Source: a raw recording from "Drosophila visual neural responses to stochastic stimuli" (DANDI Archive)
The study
The authors alter ion channel expression in single neuron types of the fruit fly motion-detection circuit, to ask how the timing of inputs to the direction-selective T4 and T5 cells sets their speed tuning. T4 receives excitation from Mi1 and Tm3, and inhibition from Mi4 and CT1.

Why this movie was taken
It is one of many recordings of single cell types in control and manipulated flies, collected to measure responses to visual stimuli; it was not chosen for what it shows. This living female carries RNAi against the calcium channel cacophony in Mi1, while Tm3 neurons in the optic lobe express GCaMP6f (brighter when calcium rises). One two-photon fluorescence panel, 930 nm excitation. Stimuli were used in the session, but those shown during this clip are not stored. The clip covers raw frames 1087-1866 of 11577, averaged in fours: 195 frames, about 0.31 s apart, 0-59.69 s, assuming 13 Hz (a series header says 3 Hz). Stored frames appear motion-corrected; 15 strongly shifted raw frames were moved back, so black margins and jumps can occur. Stripes or uniform flicker are probably stray stimulus light. Fixed contrast, 1 px smoothing, 2x enlargement; bleaching uncorrected. Scale unknown; orientation may be rotated or mirrored.

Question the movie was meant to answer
Does Tm3 fluorescence change over this minute in a fly with cacophony RNAi in Mi1, and if so, where and when?

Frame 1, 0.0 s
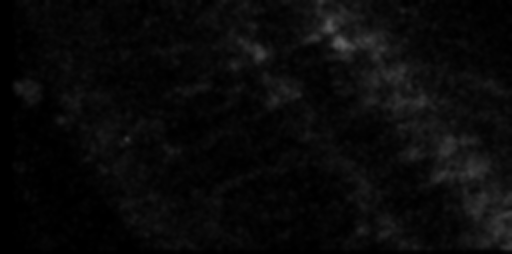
Tm3 neurons relay brightness increments through the fly's optic lobe. From other work, each sends a process through the medulla with arbors in several layers, contacts T4 dendrites in the deep medulla, and continues to the lobula. Its main drive comes from the lamina cell L1, whose glutamate output is sign-inverting, so light that hyperpolarizes L1 depolarizes Tm3 and lets calcium in. Tm3 and Mi1 run in parallel as excitatory inputs to T4, while Mi4 and CT1 supply inhibition; the relative timing of these inputs is thought to help set T4's speed tuning.

Here the RNAi targets cacophony, the main presynaptic voltage-gated calcium channel, in Mi1 and not in Tm3. Any effect on Tm3 would therefore be indirect, through altered Mi1 output in the circuit, and one fly without a control cannot show it.

At the start, Tm3 GCaMP6f is dim overall, consistent with low calcium, although weak expression would look the same. The signal is strongest in a patchy band of neurite clusters, probably one arbor layer with column-sized units, with a few brighter varicosities at one end. A second, fainter group of patches and thin strands probably belongs to other layers or connecting axons. No response can be judged from a single frame.

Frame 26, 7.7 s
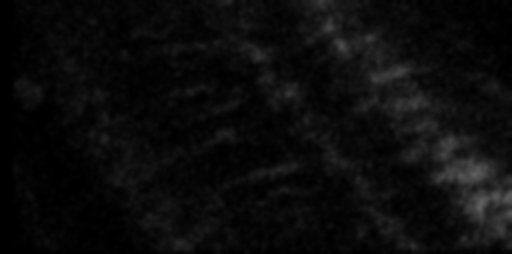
Tm3 calcium stays near its starting level for about 6.5 s, then appears to rise between 6.5 and 7.7 s. The clearest increase is in two neighbouring column-sized clusters at one end of the brightest arbor layer, where GCaMP6f exceeds its earlier frame-to-frame variation. Another short neurite farther along that layer also brightens, while the varicosities at the opposite end do not exceed their initial level. That unevenness argues against a uniform flash of stray light.

Thin parallel processes crossing between layers also stand out more clearly, supporting the earlier reading that they are Tm3 axons linking arbors within columns. A brightness increment in part of the visual field could depolarize these Tm3 cells and open their calcium channels, but the stimulus is unknown. Because the strands fade in and out earlier, a small focus shift could contribute, and one frame cannot yet show how long the rise lasts.

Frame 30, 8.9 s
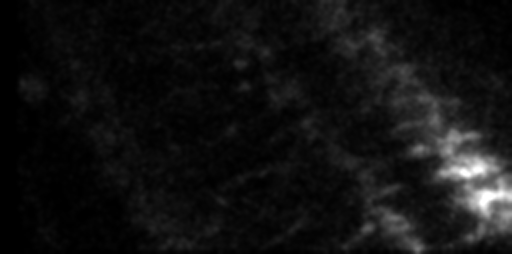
Tm3 calcium now rises strongly and locally. The two neighbouring column-sized clusters noted before far exceed their earlier fluctuations: one brightens first by 8.3 s, both are weaker at 8.6 s, then both jump within one frame interval to their highest level so far at 8.9 s. The dip may be a brief tissue or focus shift rather than calcium leaving the cells.

The nearest end of the second arbor layer also brightens, while both layers stay dim toward their opposite ends. Because Tm3 processes cross the layers in this direction, the paired rise probably reflects the same few columns depolarizing and admitting calcium at several arbors. In a retinotopic medulla, that fits a brightness increment in one part of the visual field, though the stimulus is unknown.

The thin axons fade as these arbors brighten, so their earlier prominence was more likely focus than calcium. The patchiness argues against stray light.

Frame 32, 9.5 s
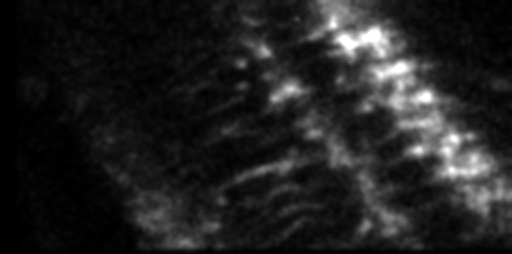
Tm3 activation travels column by column along the medulla in about 0.6 s. In the brightest arbor layer, GCaMP6f is highest in the two clusters noted before, then in their neighbours at 9.2 s, and by 9.5 s at the opposite end, while the first clusters are already dimming. The second layer brightens in the same direction, so each column's arbors probably admit calcium together. The earlier local rise was thus the start of a sweep.

Because columns map visual space, this order fits a bright edge or bar crossing the visual field and depolarizing successive Tm3 cells; the stimulus remains unknown. A focus shift may sharpen the last frame, but would not easily explain a front that advances while its rear fades.

The thin axons and a fainter, more distant arbor layer now brighten too, so the axon signal, earlier credited mainly to focus, probably includes calcium. Tm3 clearly responds in this fly, but without a control the effect of Mi1 cacophony RNAi stays unknown.

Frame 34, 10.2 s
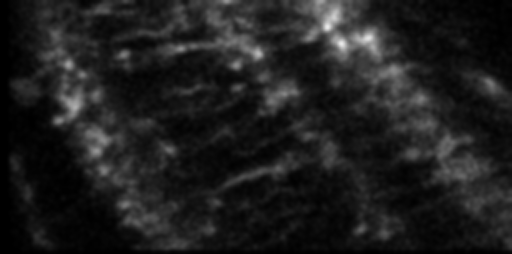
Tm3 calcium is now falling across most of the brightest arbor layer. GCaMP6f drops sharply in most clusters by 9.8 s and more slowly afterward, while the end reached last by the sweep stays brightest at 10.2 s. The second layer fades similarly, and its last-reached end holds on longer. This fits the stimulus having moved on: as Tm3 cells repolarize, calcium channels close and pumps clear calcium, with indicator kinetics smoothing the decay.

The distant arbor layer instead brightens, from the early columns toward the late ones, and the axons leading to those late columns stand out. Calcium may peak later in these arbors of the same cells. However, patches outside the layers appear too and the fading arbors lose fine detail, so a focus shift probably contributes to both the abrupt drop and the new layer. The earlier claim that the axon brightening includes calcium is therefore less secure, though the column-by-column order still supports a real response.

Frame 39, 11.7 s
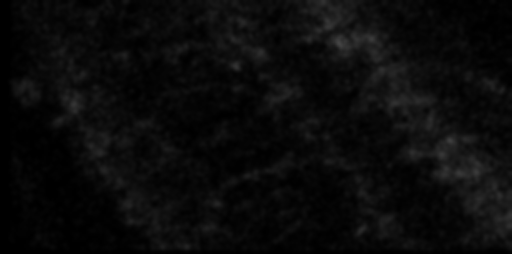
Tm3 cells are returning toward rest, and calcium falls in every visible arbor layer. Without new depolarization, calcium channels stay closed while pumps and exchangers clear calcium, and GCaMP6f unbinding adds a lag. The loss is steepest by 10.8 s and then slows, as expected for roughly exponential clearance. The columns reached last by the sweep lose the most, so by 11.7 s they are only about as bright as the early columns, and the trace of the travelling wave is nearly gone.

The distant arbor layer holds much of its signal at 10.5 s, when the brightest layer has already dropped, and then fades too. This supports later calcium there, though why is unclear. A rounded profile beyond that layer, possibly a cell body, also dims, losing most of the signal it had gained above its early level. It is therefore no fixed reference, and may be a Tm3 soma sharing the response. The same axons and clusters stay recognizable as they dim, so a focus shift alone explains this decay poorly, and the axon signal at 10.2 s probably did include calcium. No second sweep appears.

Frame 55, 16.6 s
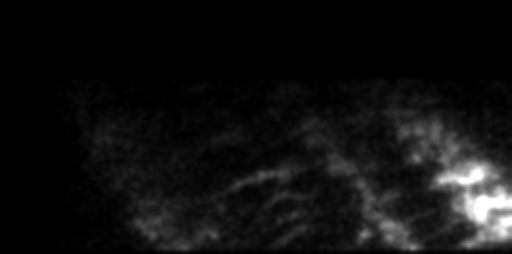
Tm3 cells complete their recovery and then activate again. From 12.6 to 15.7 s, GCaMP6f stays at its starting level in every layer, so the first wave left no lasting calcium. The signal jumps at 16.0 s, and by 16.6 s neighbouring column-sized clusters are intensely bright at the end of the brightest layer where the first sweep also began, falling off steeply along the layer.

The second layer, the linking axons and the distant layer also brighten toward that end. This supports calcium entering several arbors of the same depolarized columns, probably in response to a new local brightness increment. It comes about 7.7 s after the first strong rise and in the same columns, so a repeated stimulus is possible but unproven.

This frame was strongly shifted, and part of the tissue is missing, including most of the opposite end of the layers. The axons keep their shape and position, so displacement alone poorly explains such uneven brightening, though a focus change may add to it. Frames from 16.0 s on are affected by displacement, so the exact starting columns are less certain, and whether this response travels cannot yet be judged.

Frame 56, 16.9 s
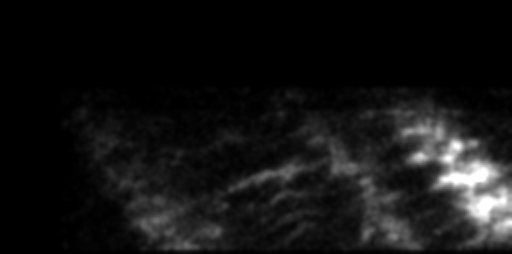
Tm3 activation is now spreading along the medulla rather than staying in one group of columns. In the brightest arbor layer, the clusters that were intense at 16.6 s remain strongly active. Farther in, several column-sized clusters that were faint brighten sharply within about 0.3 s. The second layer shows a weaker version of the same shift, no longer rising at its starting end and brightening farther along.

This fits successive Tm3 cells depolarizing and admitting calcium as a bright edge or bar crosses the visual field. It starts at the same end as the first sweep and advances the same way, which would suggest repeated motion in one direction, but the stimulus is unknown and much of the layer's other end is still out of view.

The axons also look sharper, so steadier tissue or better focus probably adds to the brightening, but would not easily favour the clusters ahead of the first ones. The distant layer gains modestly at the corresponding end, as expected if the same cells are filling with calcium, but does not yet show a clear front.

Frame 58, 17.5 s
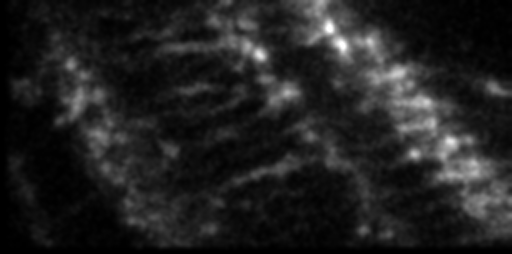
Tm3 activation has now travelled along the medulla, in the same order as the first sweep. In the brightest arbor layer, GCaMP6f falls steeply in the clusters that fired first. Clusters farther in are brighter at 17.2 s and then begin to dim, and by 17.5 s the strongest signal lies in small varicosities near the end that the first sweep reached last. The second layer follows the same order.

The distant layer also dims at its starting end and now shows bright patches toward the other, so it has joined the front. Linking axons fade in the early columns while others stand out in the late ones, supporting calcium entry throughout the same cells.

This fits a bright edge or bar moving the same way again and depolarizing successive Tm3 cells, with the stimulus still unknown. Because the late columns were partly out of view until 17.5 s, their onset cannot be timed, but the decay behind the front occurs in tissue visible throughout.

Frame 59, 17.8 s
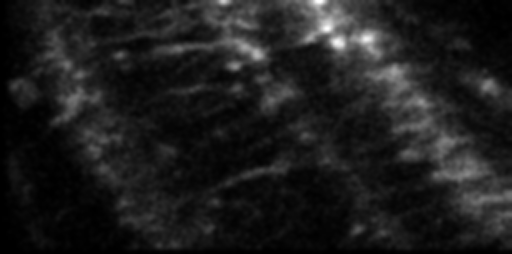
The second wave of Tm3 activity has reached the columns where the first sweep also ended, and the columns behind it are recovering. In the brightest arbor layer, GCaMP6f falls within about 0.3 s across the middle clusters that were active at 17.5 s, while the late-column varicosities stay intense and a neighbouring one brightens. The second layer follows: its mid-layer cluster fades as signal holds at the late end. The axons there stand out more, and the distant layer gains a little at the same end, consistent with calcium persisting or still rising throughout these last cells.

This fits a bright edge or bar leaving the earlier columns, so their Tm3 cells repolarize and calcium entry stops while clearance continues. The fading arbors also lose fine detail, and the possible cell body beyond the distant layer brightens, so a small focus shift may exaggerate the drop, although a Tm3 soma could also brighten with its own calcium. Focus would less easily explain the late columns staying bright or brightening in all three layers.

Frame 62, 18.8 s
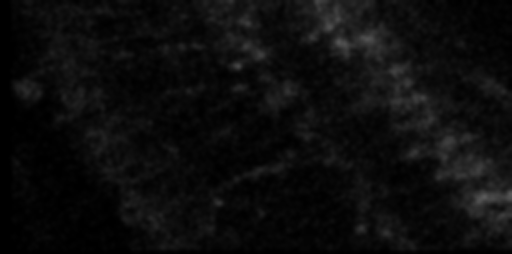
Tm3 cells are recovering from the second wave, and no new activation follows in this interval. GCaMP6f falls by 18.2 s in most late-column varicosities at the end where both sweeps finished. One neighbour declines more slowly, remaining the brightest through 18.5 s before it too fades by 18.8 s. The columns that fired first in this wave had already lost most of their signal and change less, so the brightness gradient left by the wave has collapsed. This fits the last Tm3 cells repolarizing once the presumed edge or bar has passed, with calcium entry stopping and pumps and exchangers clearing the rest.

The linking axons and the distant layer dim in parallel, supporting calcium throughout these cells. This time the distant layer rose almost together with the brightest one and outlasts it only slightly, which weakens the earlier suggestion of later calcium there. The possible cell body loses about a third of its brightness, less than the arbors do. Slow clearance in a Tm3 soma could explain that, and the softer arbor detail leaves room for a small focus contribution.

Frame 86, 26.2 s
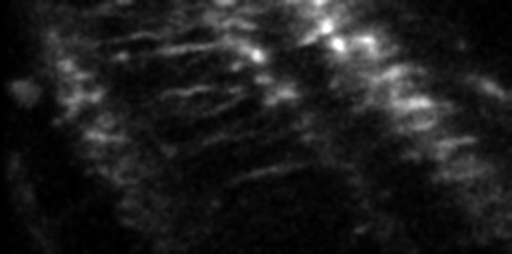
Tm3 cells stay quiet for about four seconds, stir weakly across the whole view, and then activate a third time. GCaMP6f sinks to its lowest level around 20 to 21 s, in every layer, as clearance after the second wave finishes. From about 23 to 25 s, all three arbor layers, the axons and the possible cell body brighten together by roughly one and a half to two times, then partly fall back by 25.5 s. A weak, field-wide depolarization would do this, but so would a small change in depth, and no front moves.

At 25.8 s calcium jumps in the brightest layer's varicosities at the end where the first two sweeps finished, while the opposite end stays at its earlier level. By 26.2 s the adjacent column-sized clusters are bright too, tapering toward the other end. The second layer, linking axons and distant layer brighten in largely the same columns, fitting depolarization and calcium entry throughout each cell. The strict localization at 25.8 s argues against stray light or a focus change, although sharper axons suggest better focus contributes.

A new brightness increment is the likely drive. It starts in the columns that fired last before, so a sweep in the reverse direction may be beginning.

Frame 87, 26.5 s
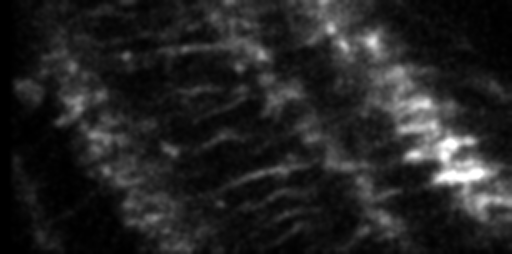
Tm3 activation is now moving along the medulla, so the third response is also a travelling wave. In the brightest arbor layer, the varicosities that were strong at 26.2 s dim but stay active, while column-sized clusters toward the opposite end, faint one frame earlier, become intense. The second layer fades at its starting end and brightens farther along; the distant layer does the same more weakly, and a new set of axons appears in the newly active columns. Calcium is therefore probably entering several arbors of the same successive cells.

A bright edge or bar crossing the visual field would explain this. The varicosities that fire first here are those the first two waves reached last, so the motion has probably reversed. Tm3 cells themselves respond to either order, as expected of inputs to T4: from other work, direction selectivity first arises in T4 rather than in the cells feeding it.

The tissue shifts slightly and focus may sharpen the late clusters, but the possible cell body changes little between these frames.

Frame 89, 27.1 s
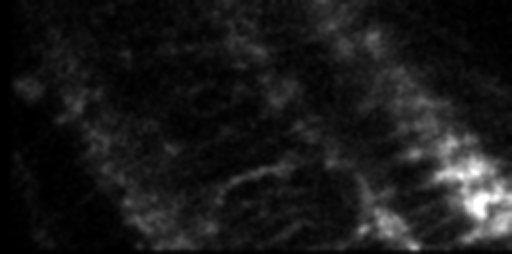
The third wave of Tm3 activation has reached the far end of the medulla in view, and the cells behind it are recovering. In the brightest arbor layer, the outermost column-sized clusters jump to intense GCaMP6f signal by 26.8 s, while the varicosities that fired first are already fading. By 27.1 s most early and middle clusters have dropped sharply. The late ones remain strongest despite starting to dim. The second layer fades along most of its length but brightens at the same late end, so these columns probably admit calcium at both arbors.

This completes an ordered sweep opposite to the first two, in about 0.6 s from end to end, similar to the first wave's pace. A bright edge or bar that has reversed direction would explain it. Early Tm3 cells would be repolarizing as it moves on, with calcium clearance following.

The distant layer follows the same order more weakly, peaking later and staying brightest at its late end. Most axons fade and arbor detail softens, so a focus shift may exaggerate the decay at 27.1 s, but it would poorly explain the second layer brightening locally.

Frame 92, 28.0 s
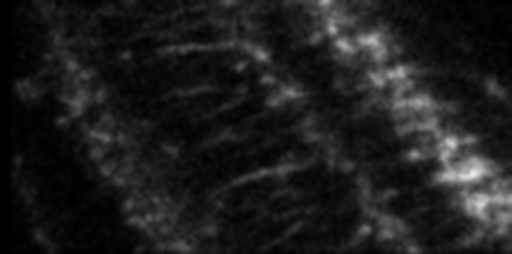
Tm3 cells reached last by the third wave recover until 27.7 s, and then many columns brighten at once. GCaMP6f falls in every layer through 27.7 s, back near its starting level in the early columns of the brightest layer and still raised in the late ones. Within the next 0.3 s it rises along all three layers together, by more than twofold in the early and middle columns, with no travelling front. The axons reappear across many columns as well.

A brightness increment over much of the visual field could depolarize all these Tm3 cells at once, and is the likelier drive. The same arbors and axons stand out as at the peaks of the waves, and the possible cell body holds its brightness rather than fading. Tissue moving back into the imaging plane could still add to the sharper detail, and one frame cannot show whether the rise will last.

The outermost late clusters stay below their 27.1 s level, so their calcium had probably fallen further before this rise. They and their neighbours still outshine the early columns, a likely trace of the wave.

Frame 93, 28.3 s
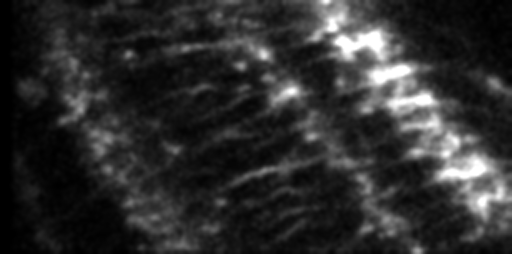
Tm3 cells activate again, strongly and broadly, only about two seconds after the third wave began. Following the rise at 28.0 s, GCaMP6f jumps again within about 0.3 s along the whole of the brightest arbor layer, most in the columns that wave had left first and in the middle ones. The rise tapers toward the late end, so the gradient left by the third wave has been levelled. The second layer nearly doubles in most columns, and the distant layer also climbs, to about four times its 27.7 s level in its early and middle columns. Calcium is therefore probably entering all three sets of arbors.

A new brightness increment over much of the visual field is the likely drive. Columns rise together over two successive frames rather than in order, which distinguishes this response from the three waves and fits a broad stimulus better than a moving edge.

Sharper clusters and axons suggest that better focus contributes. However, the possible cell body brightens too, and stray light would have lifted the dark tissue between layers as much as the arbors, which it does not. The signal reaches display saturation in several clusters, so the true peak may be higher.

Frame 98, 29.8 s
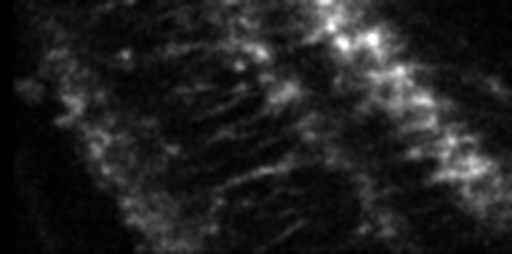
Tm3 calcium is falling in most columns at once, with no new front. In the brightest arbor layer, the outermost clusters at the end the third wave reached last drop first, by 28.6 s. The middle clusters fade more gradually through 29.8 s, while the opposite end stays brightest even as it dims. The second layer's main cluster flickers but ends dimmer, and its late end fades too.

Several columns rose together at 28.3 s and no sweep followed, so a broader brightness increment, or one held in place, now fits better than a moving edge starting there. The decay is more gradual than the abrupt losses during the sweeps, perhaps because Tm3 drive weakens slowly while pumps and exchangers clear calcium. The possible cell body and distant layer barely change and several axons persist, so focus or bleaching alone explains the loss poorly, though softer detail at 29.2 s suggests brief tissue movement.

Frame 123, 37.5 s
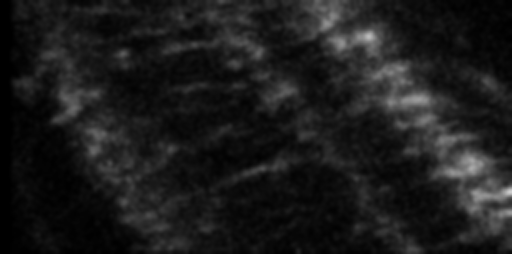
Tm3 cells recover only partly from the broad activation and settle at a raised level, without a new sweep. In the brightest arbor layer, GCaMP6f falls in the early and middle columns until about 33 s, with the early-end varicosities holding out longest, yet it remains at least twice its level before the first wave. The distant layer barely declines and stays about five times its starting level. After each wave every layer had returned to, or was rapidly nearing, that level, so this plateau is a different state. Continued depolarization by an ongoing stimulus or a brighter background would explain it, with calcium entry balancing clearance, though the stimulus is unknown.

From 33.8 s the outermost late-end clusters brighten, and by 35 to 37 s most of both nearer layers is brighter together before easing by 37.5 s. No front crosses them. Renewed Tm3 drive is possible.

Tissue movement probably contributes to these later ups and downs: compact arbors become elongated streaks, axons blur and then sharpen, and the small profile outside the layer fades and returns. A depth change explains the plateau itself less easily, because the arbors seen are those seen at the peaks of the waves.

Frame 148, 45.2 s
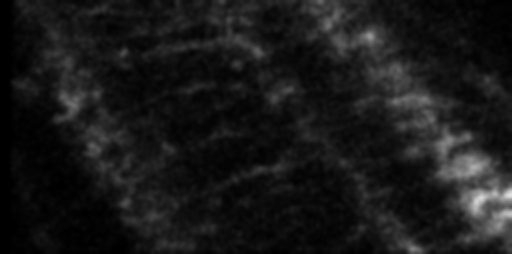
Tm3 calcium drifts down from its plateau, then brightens again in the columns where the first two waves began. Between 37.5 and 44.0 s, GCaMP6f in the brightest arbor layer declines with brief partial rebounds and no travelling front. The distant layer stays distinct, even sharpening in places, and keeps several times its starting brightness, so Tm3 arbors probably still carry raised calcium there. A depth change may account for part of the loss in the nearer layers. At 44.0 s every layer dips together for a moment, which looks more like tissue movement than calcium.

Within one frame interval, by 44.3 s, the outermost clusters double, and the second layer's corresponding end rises with them, tapering toward the opposite end. They remain bright at 45.2 s. Axons sharpen too, so better focus contributes. However, compared with the similarly sharp view at 37.5 s, the outermost clusters are brighter and the opposite end dimmer, which fits local calcium entry.

A new brightness increment in that part of the visual field is a possible drive, but no front has moved yet. The tissue also sits slightly displaced in these frames, so a movement that exposes these arbors cannot be excluded.

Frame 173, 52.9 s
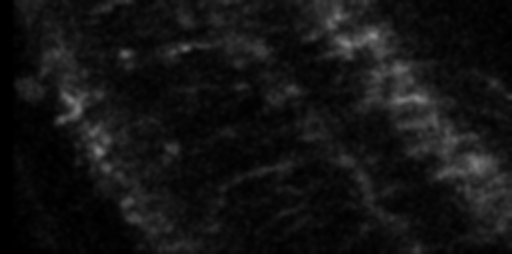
Tm3 cells hold the local activation for at least about 2.5 s, then lose it without a visible sweep. In the outermost clusters of the brightest arbor layer, GCaMP6f stays high through 47.7 s, falls steeply by 49.2 s and remains low to 52.9 s. The second layer's corresponding end follows the same course, while the neighbouring cluster farther in only dims and the opposite end shows no comparable rise. The suggestion of another sweep starting at 45.2 s is therefore not supported, although a quick one during the drop cannot be fully excluded.

A brightness increment held over a few columns could keep these Tm3 cells depolarized, with calcium clearing once it ends. However, the outermost arbors also change from compact, bright processes to diffuse signal, while the distant layer and possible cell body stay distinct. A tilt or depth change may thus explain part of both the plateau and its loss. The weak differences afterward are no larger than focus fluctuations, so they show no new response.

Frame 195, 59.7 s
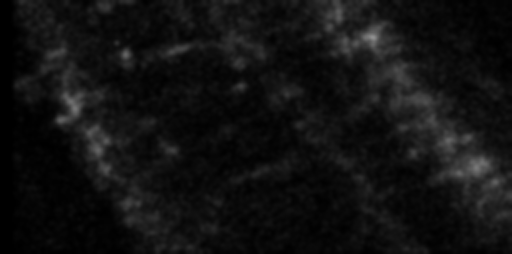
Tm3 cells show no new travelling wave, and their late-end signal now looks strongly tied to tissue position. In the brightest arbor layer, the outermost clusters regain compact, bright processes by 54.2 s while the rest of the layer changes little. Most of the layer then brightens together at 55.1 s, dips, partly recovers by 58.5 s and falls by 59.7 s. The second layer's corresponding end roughly follows.

Renewed depolarization of those few columns is possible. However, the distant layer softens as they appear at 54.2 s and is compact again when they vanish at 59.7 s, as at 52.9 s, so a tilt or depth change probably moves these arbors through the imaging plane. Their brightness at 58.5 s, with the distant layer fairly distinct, leaves room for some calcium. The local activation I described at 45.2 s is therefore less secure.

Tm3 cells also end the minute above their starting level: the brightest layer is roughly one and a half times and the distant layer about four times as bright as before the first wave. Sustained depolarization under an ongoing stimulus could hold calcium up. Across the minute, two sweeps in one direction, a third in reverse, and this broad, lasting rise are the firmest evidence of Tm3 calcium responses. Without a matched control, they do not reveal what losing cacophony in Mi1 does.

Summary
Tm3 neurons carry brightness increments through the medulla, with arbors in several layers that each collect L1 input from several neighbouring columns (PMC4496578). From other work, light depolarizes them mainly through sign-inverting L1 input, and calcium enters. Here Tm3 GCaMP6f starts dim, rises locally from 7.7 s, and crosses the columns by 9.5 to 9.8 s. The signal has nearly gone by 11.7 s. A second wave runs the same way from about 16 to 17.8 s and has largely decayed by 18.8 s. A third, from 25.8 to 27.1 s, runs in reverse. Arbors in two layers, and more weakly a third layer and the linking axons, brighten in the same order, so calcium probably rises throughout each cell. A moving edge or bar would explain this, but the stimulus is unknown. From 28.0 to 28.3 s many columns brighten together. This response decays only partly: every layer stays above its starting level for most or all of the remaining half minute, most clearly the distant layer. Later changes, including the local rise at 44.3 to 48.3 s, are entangled with tissue movement, and no further sweep is seen.

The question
Yes: Tm3 fluorescence changes in this fly, in two ways. The firmest are the waves at 8.3-10.2, 16-17.8 and 25.8-27.1 s, strongest in the brightest arbor layer and echoed in the others. A front that advances while its rear fades, in either direction, is hard to blame on focus or stray light. The second is the broad, lasting rise from 28.0 s. It is probably calcium, because the same arbors are seen as in the waves and dark tissue gains far less, with focus perhaps adding to it. Its later fluctuations, from 33.8 s onward, cannot be divided between calcium and depth. Two control flies in this dataset show Tm3 arbors rising together for about 5 to 6 s in every 10 s, but the stimuli may differ, so nothing here shows what losing cacophony in Mi1 does.

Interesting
1. Tm3 waves run twice in one direction and then in reverse, about 7.5 to 9.5 s apart; the first and third cross the view in 0.6 to 0.7 s. This could reflect a stimulus moving in varied directions across a retinotopic map. I am confident of the order, less of the cause. Aligning the trace with a stimulus log and mapping each column's receptive field would test it. Durations assume 13 Hz and would be over four times longer at 3 Hz.

2. Activity changes from brief waves, each ending at or near the starting level, to a plateau from 28 s, when the distant layer settles at about four to five times its starting brightness. A change to an ongoing stimulus or a brighter background could hold Tm3 depolarized; a slow change in depth is less likely but not excluded. I am fairly sure of the plateau, unsure of its cause. The stimulus log and a calcium-independent reference fluorophore to track depth would test this.

3. The distant layer rises 0.5 to 0.7 s after the brightest layer in the first wave, but nearly together with it in the second and third. Arbors of one cell might handle calcium differently, but the tissue also shifted during the first wave, so movement is the likelier reason. My confidence in a real delay is low. Fast volumetric imaging of single labelled Tm3 cells, with voltage and calcium indicators, would tell.

